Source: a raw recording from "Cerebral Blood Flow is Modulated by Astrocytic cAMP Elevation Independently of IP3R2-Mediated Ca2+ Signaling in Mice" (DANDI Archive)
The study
Astrocytes wrap the brain's blood vessels. The authors ask whether raising astrocyte cAMP changes vessel diameter, and whether this needs calcium release through IP3 receptor type 2 (IP3R2). AAV delivers bPAC, an enzyme that makes cAMP under blue light, to mouse cortical astrocytes.

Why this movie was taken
It is one of a set of recordings of IP3R2 wild-type and knockout mice given the same light pulse. This one is an awake wild-type female, 15 weeks, somatosensory cortex seen from above with a one-photon macroscope. Albumin-mScarlet labels plasma, so surface vessels are bright; cAMP and calcium are not shown. Left: fluorescence. Right: smoothed change from the first 14 s, -5% (black) to +5% (white), mid-grey none. Bright lines along both walls mean widening, dark lines narrowing; one bright and one dark wall means movement. Blue light is on at 14.2-15.2 s; dimming of all vessels then is light leak. Slow, even brightening can come from background bleaching. The clip is an excerpt (raw frames 255-704 of 1600), 0-89.4 s, 150 frames about 0.6 s apart, each averaging 3 raw frames. Small sideways shifts were corrected and broad brightness changes divided out. Scale not recorded; view may be rotated or mirrored.

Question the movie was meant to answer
Does the diameter of surface vessels change after the light pulse, and if so in which vessels, in which direction and when?

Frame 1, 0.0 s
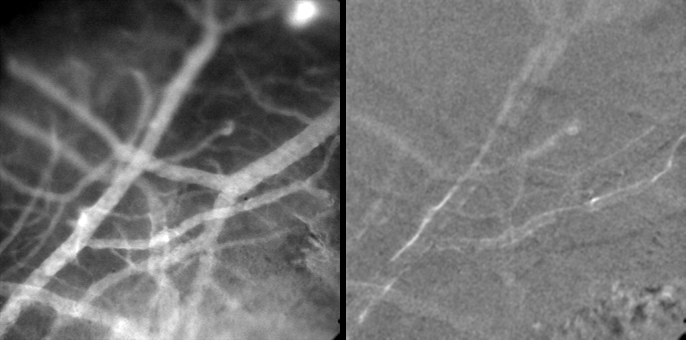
The pial vessels on the surface of somatosensory cortex are filled with albumin-mScarlet plasma, so each bright band reports a lumen. Arterioles are ringed by smooth muscle, whose calcium-driven tone sets their diameter; venules have little contractile muscle and mostly follow flow and pressure passively. Astrocyte endfeet, unseen here, form the glia limitans beneath the surface vessels and wrap the branches that dive into cortex. The light pulse at 14.2 s will make bPAC raise cAMP in these astrocytes, testing whether that alone alters vessel tone. This wild-type mouse retains IP3R2, so astrocytic calcium release remains available.

Before light, the vessels are already not static. The winding vessel crossing below the broad trunks carries bright lines along both walls, so it is slightly wider now than its average over the first 14 s. That mobility suggests an arteriole, perhaps in spontaneous vasomotion or an arousal-linked dilation, as is common in awake mice. A short branch ending in a bulb, probably diving into cortex, is also brighter. The long diagonal trunk has one strong line without a clear dark partner, which could be one-sided widening or a narrow arteriole alongside it. The other broad trunk, probably a vein, shows little wall change. Any light response must exceed this resting fluctuation.

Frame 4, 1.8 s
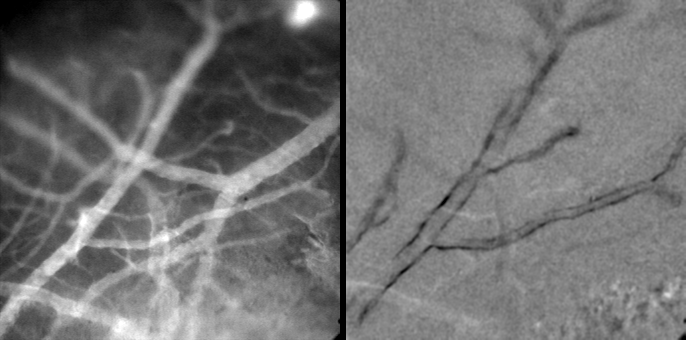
The pial arterial tree is constricting spontaneously, more than 12 s before the light pulse, so bPAC activation cannot be the cause. The slight widening fades by 0.6 s. Narrowing appears at 1.2 s and deepens by 1.8 s along the long diagonal trunk, the winding branch, the short branch ending in a bulb and a smaller vessel to one side. Both walls darken along much of the trunk and winding branch, which indicates loss of lumen rather than sideways movement.

The other broad trunk barely changes, supporting its identity as a vein. The diagonal trunk now looks like an artery itself, correcting my suggestion of a narrow arteriole alongside it. The bulb is probably where an arteriole dives into cortex.

Near-simultaneous narrowing suggests a shared drive raising smooth-muscle calcium, perhaps noradrenergic or sympathetic input with an arousal shift, or vasomotion coordinated through gap junctions. Neither is measured here. This sets a substantial resting fluctuation against which to judge the light response.

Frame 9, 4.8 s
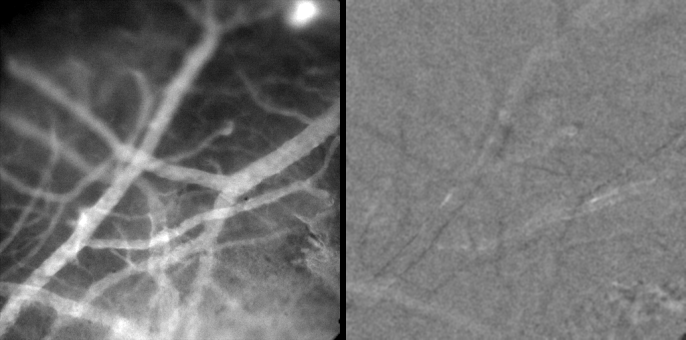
The arteries finish constricting and relax again within about 2.5 s, still well before the light, so this is resting tone rather than a bPAC response. Narrowing is strongest at 2.4 s, when both walls of the diagonal trunk and winding branch are darkest. Recovery is staggered: the short branch with the bulb and the small side vessel are almost back to baseline by 3.0 s, the winding branch largely by 3.6-4.2 s, and the trunk last, near 4.8 s. A stretch of the winding branch now has faint bright edges, perhaps a slight rebound.

Smooth-muscle calcium is probably falling, letting myosin dephosphorylate and pressure reopen the lumen. Thinner branches may simply relax faster, or relaxation may spread upstream toward the trunk, as conducted dilation does in other work. The few-second timescale fits vasomotion, though one cycle does not establish a rhythm. The broad vein shows only a thin one-sided edge change, without clear narrowing.

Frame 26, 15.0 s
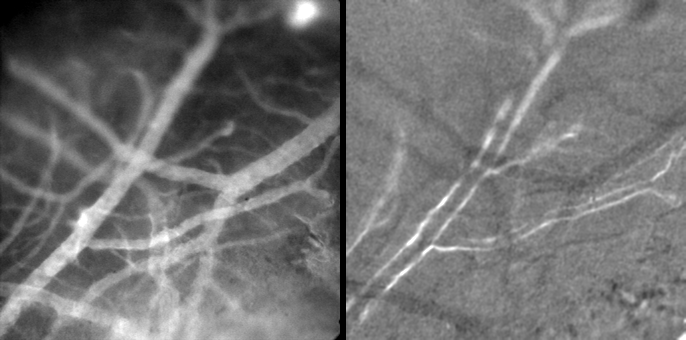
The arterial tree keeps swinging between dilation and constriction, so the light arrives on an already oscillating baseline. The diagonal trunk, winding branch, short bulb-ended branch and side vessel widen together by 6.6 s, the trunk by about 9%, with both walls bright, so the faint edges at 4.8 s were probably the start of this dilation. They are narrowest at 9.0 s, the trunk about 5% below its average. The short branch again recovers first, while the trunk is still narrow at 9.6 s. A smaller peak follows at 11.4 s (about 6%), and the trunk closes only partly by 12.6 s.

The 4-5 s spacing lies near the upper end of the 0.05-0.25 Hz band assigned to vasomotion in awake mice (PMC12361817), though arousal or movement could pace it. As the arteries reopen, a probable vein crossing the trunk brightens across its full width at 10.2-10.8 s without wall lines, so a plasma-rich stream probably passes.

By 15.0 s the trunk is again about 10% wide, but this opening began by 13.8 s, before the light, so bPAC cannot have started it. The veins dim diffusely without paired wall lines, which fits light leak rather than narrowing.

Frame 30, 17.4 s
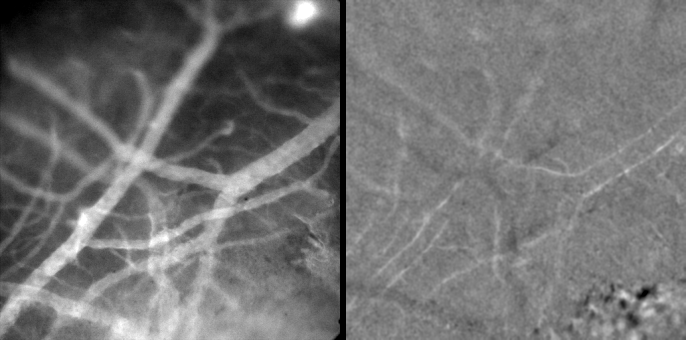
The arteries complete their widest dilation so far and lose it within about two seconds, so the light pulse falls on one large swing without a sustained response. Lumens peak at 15.6-16.2 s, the trunk about 13% above its pre-light average against 9% at 6.6 s, with both walls bright along trunk and winding branch. The bulb-ended branch fades first, as before; most arterial widening has gone by 16.8 s as smooth muscle regains tone, and by 17.4 s only faint lines remain. The peak comes 4-5 s after the one at 11.4 s and its rise began before the light, so vasomotion explains its timing. Its extra height could still reflect arousal, an early effect of cAMP, or blue light itself, which relaxes arteriolar smooth muscle in mice without opsins (PMC5290324).

The broad vein is now slightly distended, about 3% wider than its average at 16.2-16.8 s and still 2% at 17.4 s, after the arteries have closed. It had begun to widen by 11.4 s, so passive filling by arterial inflow is likelier than a response to the pulse. Paired wall lines are not what recovery from light leak would produce.

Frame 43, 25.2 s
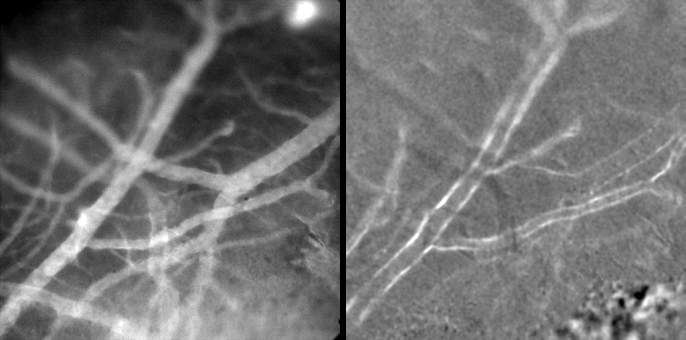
The arterial tree goes through two full dilations, at 21.0 and 25.2 s, so the wide opening about 10 s after the light pulse is another swing of the same cycle. From near baseline at 18.6 s the trunk widens by about 9% at 21.0 s, with both walls bright, and closes within about a second; at 22.2-22.8 s trunk and winding branch are 2-5% narrower than before the light. By 25.2 s the trunk is about 10% wide, with the winding and bulb-ended branches, side vessel and fork open too. Neither peak exceeds the one at 15.6 s. A ten-second delay would leave time for endfoot signals such as prostaglandins or potassium, but nothing singles this cycle out.

The branches leave the trunk at acute angles pointing toward the fork, so the fork is probably its distal end. Fork and winding branch open a few tenths of a second before the trunk, so dilation probably travels upstream, as stimulus-evoked dilation does in awake mice (PMC7481125).

The broad vein stays about 2% wider, both walls moved outward, one more than the other. A branching vessel that hardly shows at rest brightens across its width at 18.0-18.6 s, perhaps carrying a brief plasma-rich stream.

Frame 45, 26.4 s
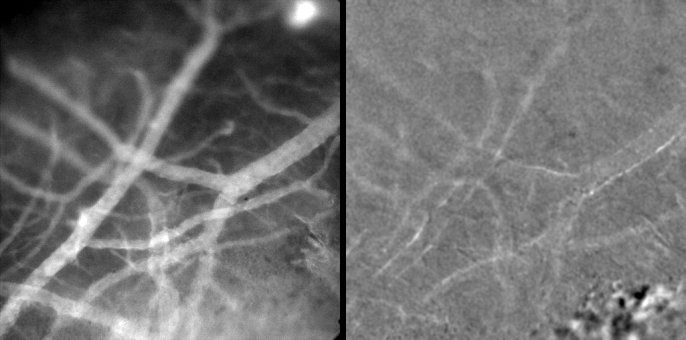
The arterial smooth muscle regains tone and ends this dilation within about 1.2 s, so the wide opening at 25.2 s was not the start of a sustained response to the light pulse. The bulb-ended branch fades first, losing about half its signal by 25.8 s, while the trunk and winding branch are still almost fully wide. By 26.4 s the branches are near baseline and the trunk keeps only 2-3% and patchy wall lines. Vasomotion explains this best, and the dilation was no larger than the one at 15.6 s, so this cycle gives no sign that bPAC enlarged it.

As the arteries narrow, several probable veins and tributaries brighten faintly across their width, some having been slightly dark at 25.2 s. A delayed pulse of blood volume or plasma-rich flow could do this, but a patch of cortex without visible vessels shifts in the same opposite phase, so altered light absorption or the correction for broad brightness changes may account for part of it. The broad vein stays about 2% wider through the closure, so its distension does not follow each arterial swing.

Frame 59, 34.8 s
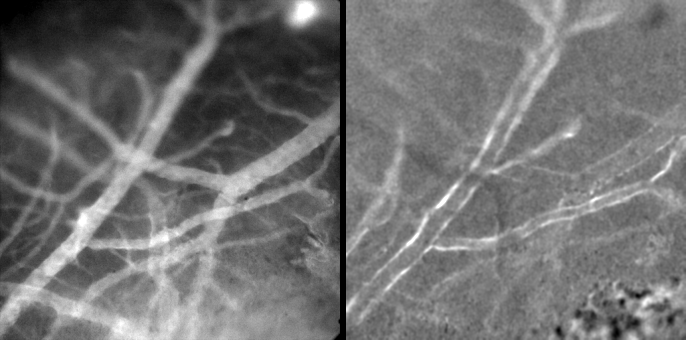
The arteries run through two more full cycles and open widely at 34.8 s, about 20 s after the light pulse, without settling into a lasting dilation. The trunk is about 4% below its average at 27.6 s, 7% above at 30.0 s and 3% below at 31.8 s, with the winding and bulb-ended branches. By 34.8 s it is about 10% wide with both walls bright, and the winding branch, bulb-ended branch, side vessel and fork at its distal end widen too. The winding branch reopens about half a second before the trunk each time, and the branches lose their dilation first, at 30.6 s.

Smooth muscle still regains tone between peaks, which argues against a steady cAMP-driven relaxation. These swings span about 10-14% of trunk width, against 11-17% before the light, so cAMP is not visibly enlarging them.

The branching vessel that lit up at 18.6 s brightens weakly again at 31.8-32.4 s, around the arterial trough. Some probable veins darken faintly at 33.6 s, in opposite phase to the arteries, though altered absorption could contribute. The broad vein stays 1-2.5% wider, so its slight distension persists.

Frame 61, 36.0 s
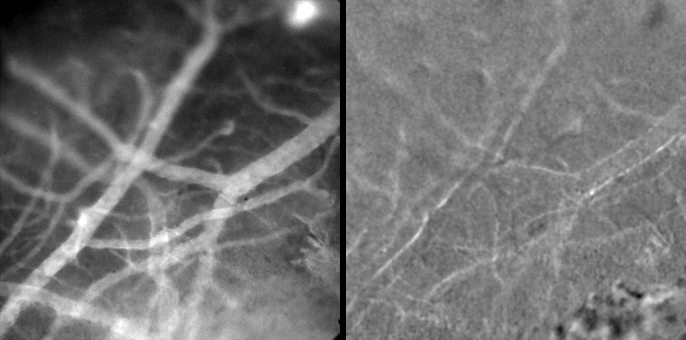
The arterial smooth muscle regains tone and closes this dilation within about a second, so the wide opening 20 s after the light pulse also failed to persist. At 35.4 s the bulb-ended branch has begun to fade while the trunk is at its widest, about 11% above its average, and the winding branch has barely closed. Most of the loss comes in the next 0.6 s, leaving 3-4% and patchy lines on single stretches of trunk wall. A sustained cAMP-driven relaxation alone should not collapse this fast, so vasomotion or an arousal-linked drive fits better, and the peak is no higher than the one at 15.6 s.

As the arteries narrow, the broad vein, its tributary and several thin, probably venous, branches brighten. The broad vein is 2-3% wider than before the light, but it was nearly as wide while the arteries were open. Its distension is therefore a standing state, probably passive, rather than a filling pulse after each dilation. A more plasma-rich stream or altered light absorption could brighten the thin branches.

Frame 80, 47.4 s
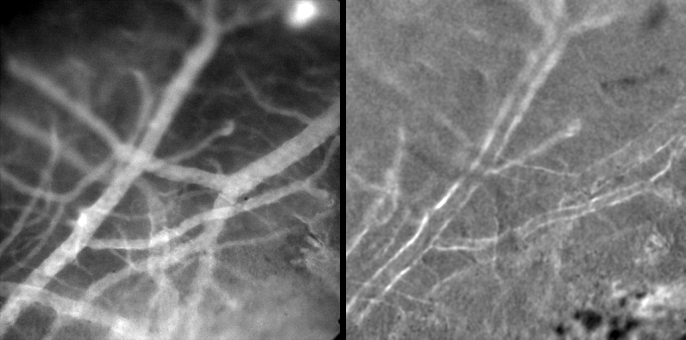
The arteries keep cycling and are wide again at 47.4 s, 33 s after the light pulse, with no sustained dilation. At 37.2 s the trunk and winding branch reach their deepest trough since the light, about 5-6% below average. They then peak at 40.2 and 43.8 s and widen again by 47.4 s, the trunk by 7-10%, with both walls bright. At 42.0 s the trunk stays about 2% wide, while at 45.6 s it is slightly narrow and part of the winding branch is 3% below average, so smooth muscle still rebuilds tone, as vasomotion would predict. The roughly 4 s spacing matches the pre-light rhythm and the swings are not larger than before, so any cAMP effect on them is not visible.

During the narrowing, the branching vessel brightens strongly: its fine branches light up at 37.2 s and its stem most at 37.8 s, when they fade, and all is gone by 39.0 s. A plasma-rich stream draining from branches into stem would look like this, and the independent course suggests an overlying dural vein. Another large probable vein then brightens across its width by 38.4 s. The broad vein stays 1.5-3% wider.

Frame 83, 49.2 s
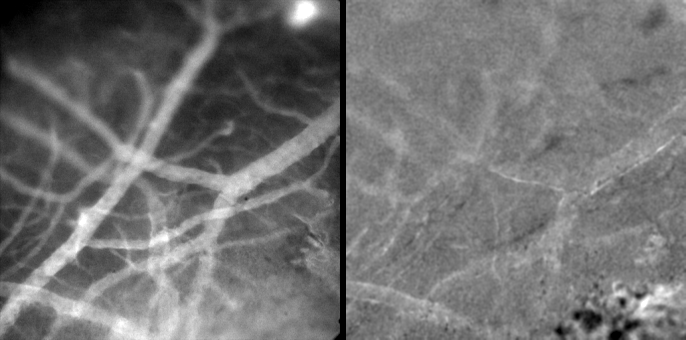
The arterial smooth muscle regains tone again and erases the dilation within about 1.2 s, 34 s after the light pulse. The arteries peak at 48.0 s, the trunk about 11% wide, with both walls of the trunk and winding branch bright. By 48.6 s trunk, winding branch and bulb-ended branch have each lost about half their widening, so they close almost together here rather than branches first. By 49.2 s the trunk is near baseline and the winding branch about 2% narrow. Return to resting calibre again favours vasomotion over a lasting cAMP-driven relaxation.

Probable veins then brighten, including one that was dark at 48.0-48.6 s, and a large one brightens across its full width at 48.6-49.2 s. A plasma-rich stream fits that event better than widening. The broad vein is about 2% wider throughout and its tributary 1-3%, so slight distension persists, with one edge line stronger than the other.

The transient branching vessel returns at 48.6 s, again during arterial narrowing, and is gone by 49.2 s. Its recurrence supports a separate, probably dural, vessel whose blood content changes briefly, perhaps with movement or pressure shifts.

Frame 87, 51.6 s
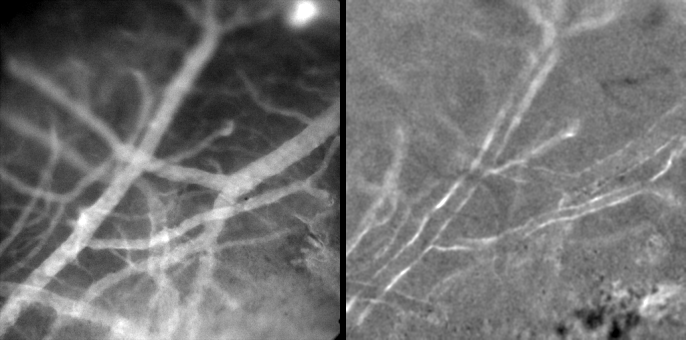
The arterial smooth muscle relaxes again and the tree opens widely by 51.6 s, about 37 s after the light pulse. Arteries are still near baseline at 49.8 s, so this is a new cycle after full recovery of tone, and roughly 4 s after the last wide phase it keeps the pre-light rhythm.

The bulb-ended branch, winding branch and side vessel open first: at 50.4 s the winding branch has already widened by about 6%, when the trunk has gained only 1-2% and shows patchy wall lines. Both trunk walls follow at 51.0-51.6 s. Earlier openings ran in the same order, which suggests faster-responding small vessels or dilation conducted upstream.

The faint venous brightening fades as the arteries widen, again in opposite phase, while the broad vein stays 2-2.5% wider. A thin branching vessel near the trunk and winding branch darkens at 49.8-50.4 s and then fades from view. Its path differs from that of the probable dural vessel, so it is a separate small vessel, perhaps briefly carrying red-cell-rich blood; a small undetected displacement could also darken it.

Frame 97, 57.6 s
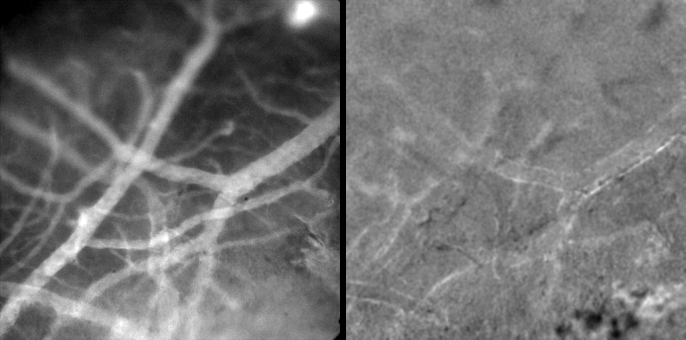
The arterial smooth muscle closes one dilation and relaxes into another, about 42 s after the light. By 52.8 s the tree has lost most of its width, and by 53.4 s the trunk is only 1% above its average. It reopens from 54.0 s, the winding branch first, reaches about 13% at 56.4 s, as wide as at 15.6 s, and is back at baseline by 57.6 s. The peaks at 52.2 and 56.4 s keep the 4-5 s rhythm.

Neither trough shows clear narrowing, and over the last several cycles the trunk has averaged about 4% wider than before the light. Astrocytic cAMP could be lowering mean tone, but so could arousal, and the pre-light average rests on only about three cycles with two deep troughs.

The broad vein (2-3%) and its tributary (2-4%) stay wider through both arterial phases, each with both walls moved outward, so a lasting slight distension fits better than displacement. The probable dural vessel brightens at 54.0-54.6 s, just after the arterial trough as the arteries begin to widen, so it is not tied to narrowing alone.

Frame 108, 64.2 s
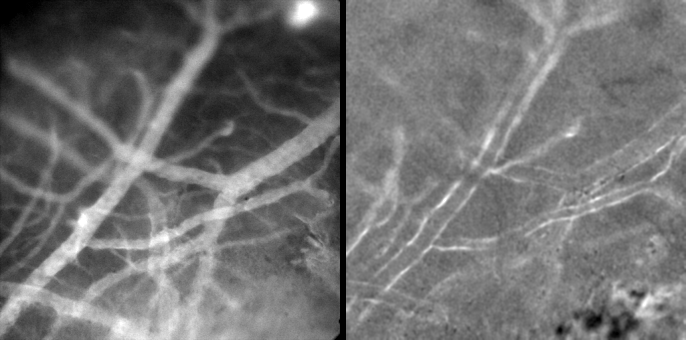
The arterial trunk largely misses one relaxation while its branches still open, and then the whole tree dilates strongly by 64.2 s, 50 s after the light pulse. From a slight trough at 58.2 s the winding branch widens by about 12% at 58.8-59.4 s, and the bulb-ended branch and side vessel with it, but the trunk reaches only 4-6%. Weak ripples follow, and at 62.4-63.0 s the trunk is 1-3% below its average. Paired bright walls then appear within 1.2 s along trunk and winding branch, with the trunk about 8% wide.

Dilation that starts in distal branches probably failed to spread fully into the trunk at 59.4 s, so coupling between smooth-muscle cells may have weakened briefly, or an arousal-linked drive lapsed. From 57.6 to 63.0 s the trunk averages only about 1% above its pre-light calibre, so any raised mean diameter is not held steadily.

The broad vein stays 2-3% wider and its tributary 2-3.5%, whether the arteries are quiet or open, supporting slight venous distension. The probable dural vessel brightens at 58.8-59.4 s, its branches and stem together with the small arterial peak.

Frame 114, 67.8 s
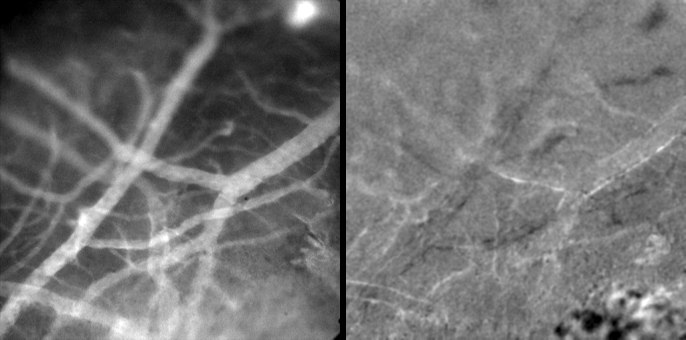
The arterial smooth muscle holds this dilation longer than most, then regains tone and carries the tree slightly past its pre-light calibre, 53 s after the light pulse. The trunk is 8-13% wide from 64.2 to 66.0 s, peaking at 65.4 s, 9 s after the last full peak, with only the weak opening at 59.4 s between them. Most width is lost by 66.6 s. By 67.8 s the winding branch is about 3% and the trunk 1-2% narrower than before the light, while the bulb-ended branch pairs a dark streak with a bright flank, so some displacement contributes.

This undershoot argues against lasting cAMP-driven relaxation, and the peak only matches those at 15.6 and 56.4 s.

The broad vein stays about 3% wider as the arteries close, and its tributary reaches 3-4%, both walls having moved outward. Slight distension therefore fits better than displacement for both. Faint brightening across the broad vein could be delayed filling or altered light absorption.

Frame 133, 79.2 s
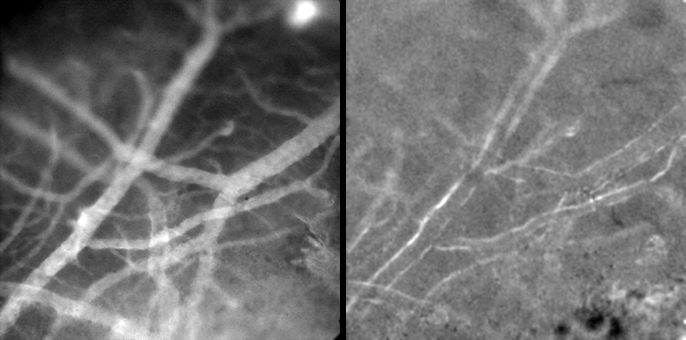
The arterial smooth muscle keeps cycling, but more weakly, and the tree is wide again at 79.2 s, 64 s after the light pulse, without holding that calibre. The trunk peaks at only about 6% at 70.2 and 73.2 s, with the winding branch slightly wider, and at 71.4 and 76.8 s trunk and branch dip 1-3% below average. Both then reopen by 79.2 s with the bulb-ended branch. Repeated recovery of tone again favours vasomotion over lasting cAMP-driven relaxation. Small, uneven peaks probably reflect variable smooth-muscle coupling or arousal.

The broad vein stays 2-3% wider. Its tributary narrows slowly, from about 4% above its pre-light width to 1.5%, over some ten seconds rather than with each arterial swing; both of its walls had moved outward, so this is probably distension being lost.

The probable dural vessel brightens strongly at 68.4-69.0 s, just after an arterial trough, and again at 72.6-74.4 s, through a small dilation and into its closure. A probable vein crossing the trunk is dark at 68.4-69.0 s and bright by 69.6 s. Blood content in these vessels is therefore changing without a fixed arterial phase.

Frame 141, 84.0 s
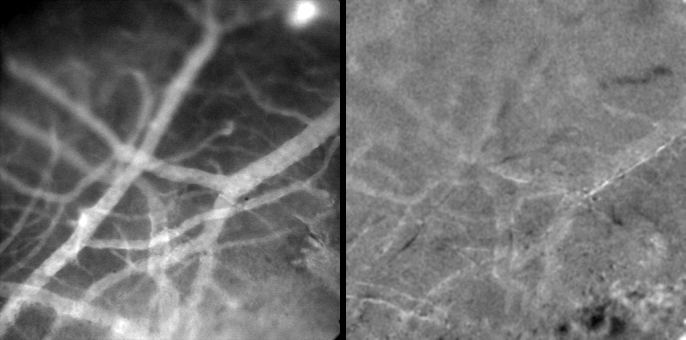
The arterial smooth muscle completes one strong dilation and a weaker one, and regains tone after each, so 69 s after the light pulse there is still no sustained response. The trunk is about 9% wide at 79.8 s and within 1% of its average by 81.0 s. It reopens to about 7% at 82.8 s, with paired walls still clear at 83.4 s, then closes within 0.6 s. At 84.0 s it is 1-2% narrow, and dark streaks mark the bulb-ended branch and short stretches of trunk wall, suggesting slight narrowing plus displacement. The two peaks are only 3 s apart, so the cycle is shorter here, still compatible with vasomotion and with weaker smooth-muscle relaxation in the second swing.

The broad vein stays about 2% wider throughout, so its stronger edge line at closure is not a new filling event; faint brightening of nearby probable veins could be delayed inflow or altered absorption. A short, thin vessel is dark at 80.4-81.0 s and 84.0 s, perhaps holding red-cell-rich blood; it follows the arterial phase only loosely. The probable dural vessel brightens at 81.6 s, just after the arterial trough.

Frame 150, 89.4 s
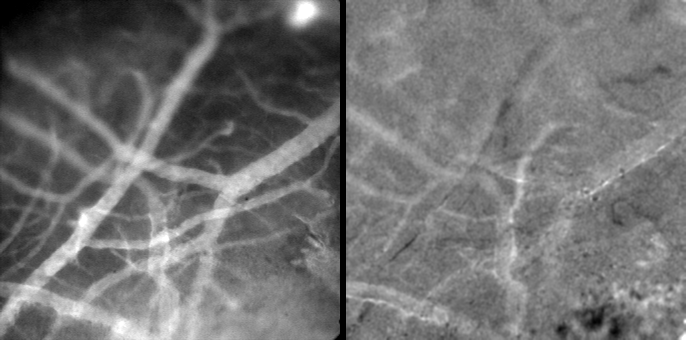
The arterial trunk barely oscillates now, so the clip ends 74 s after the light pulse without a sustained dilation. The winding branch still widens by about 8% at 86.4 s and 6% at 88.2 s, but the trunk gains no more than 3%, and by 89.4 s it is 1-2% below its average. These small peaks come 2-3 s apart, so distal branches probably keep relaxing while the swing spreads poorly into the trunk. Transient cAMP effects on tone remain possible; one recording cannot separate them from arousal.

The probable dural vessel lights up twice. At 84.6 s its thin branches and stem brighten, and by 85.2 s the branches have dimmed while the stem is brighter. The same order repeats at 88.8-89.4 s, so a plasma-rich stream probably passes from branches into stem, as in a draining vein, which makes changing blood content likelier than filling and emptying. At 89.4 s several probable pial veins also brighten across their width, probably carrying similar streams, while the broad vein stays about 2% wider.

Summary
The smooth muscle of pial arterioles sets their calibre, veins respond mostly passively, and astrocytes beneath them may release vasoactive signals when bPAC raises cAMP. Here the arterial tree oscillated throughout, usually every 4-5 s. Before the light the trunk swung from about -8% (2.4-3.0 s) to +9% (6.6 s). A rise that began before the pulse peaked at 15.6 s (+13%) and was gone by 17.4 s. Peaks of 7-13% followed at 21.0, 25.2, 30.0, 35.4, 40.2, 43.8, 48.0, 52.2, 56.4, 65.4 and 79.8 s. Each closed within a few seconds, often past pre-light calibre (37.2, 67.8, 71.4 s). From 58 s trunk peaks were more often weak (59.4, 70.2, 73.2 s), and after 84 s it barely moved. This fits vasomotion, though arousal or movement could pace it. The broad vein widened by about 2-3% from 11-16 s and stayed so.

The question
The movie answers this partly. Surface arteries dilate after the pulse, but intermittently, as they did before it, and 89.4 s shows no lasting dilation. The swings are not larger than before. The trunk averages about 4% wider from 15 to 60 s and 1-2% after 75 s, but the reference covers only about three cycles, so this modest shift may be chance, arousal or cAMP. The vein's distension began before the light. Four companion recordings with readable arteries (three wild-type, one knockout) also show intermittent dilations before and after the light and none held to the end. In all four the arteries widen slightly at about 15-16 s, mostly no more than they do spontaneously. Such an early rise, seen in the knockout too, would not need IP3R2; arousal or blue light itself, which dilates arterioles in naive mice (PMC5290324), could cause it. Single recordings cannot test IP3R2, and later responses lie outside this clip.

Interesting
1. Distal branches open before the trunk: the winding branch led nearly every cycle by about 0.3-0.4 s (clearly at 50.4 and 58.8 s), and the fork led too, while closing is almost simultaneous. Dilation may spread upstream, as evoked dilation does in awake mice (PMC7481125). I am fairly sure of the order, less of the cause. Faster imaging with smooth-muscle calcium along the tree would test this.

2. A branching vessel barely visible at rest brightens repeatedly (18.6, 32.4, 37.8, 48.6, 54.6, 59.4, 69.0, 73.8, 81.6, 85.2, 88.8 s), often near or just after arterial narrowing but without a reliable phase. Brightness passes from branches to stem (37.2-37.8, 84.6-85.2, 88.8-89.4 s), so it may be a dural vein receiving plasma-rich streams. Its identity is moderately likely. Two-photon depth imaging, labelled red cells and movement tracking would test it.

3. Probable veins often brighten as arteries close (26.4, 36.0 s). A vessel-free patch of cortex shows the same opposite phase, so altered light absorption or the correction for broad brightness changes may explain part of it. I have low confidence in delayed filling. Venous diameter, red-cell flux and haemoglobin imaging would separate these.

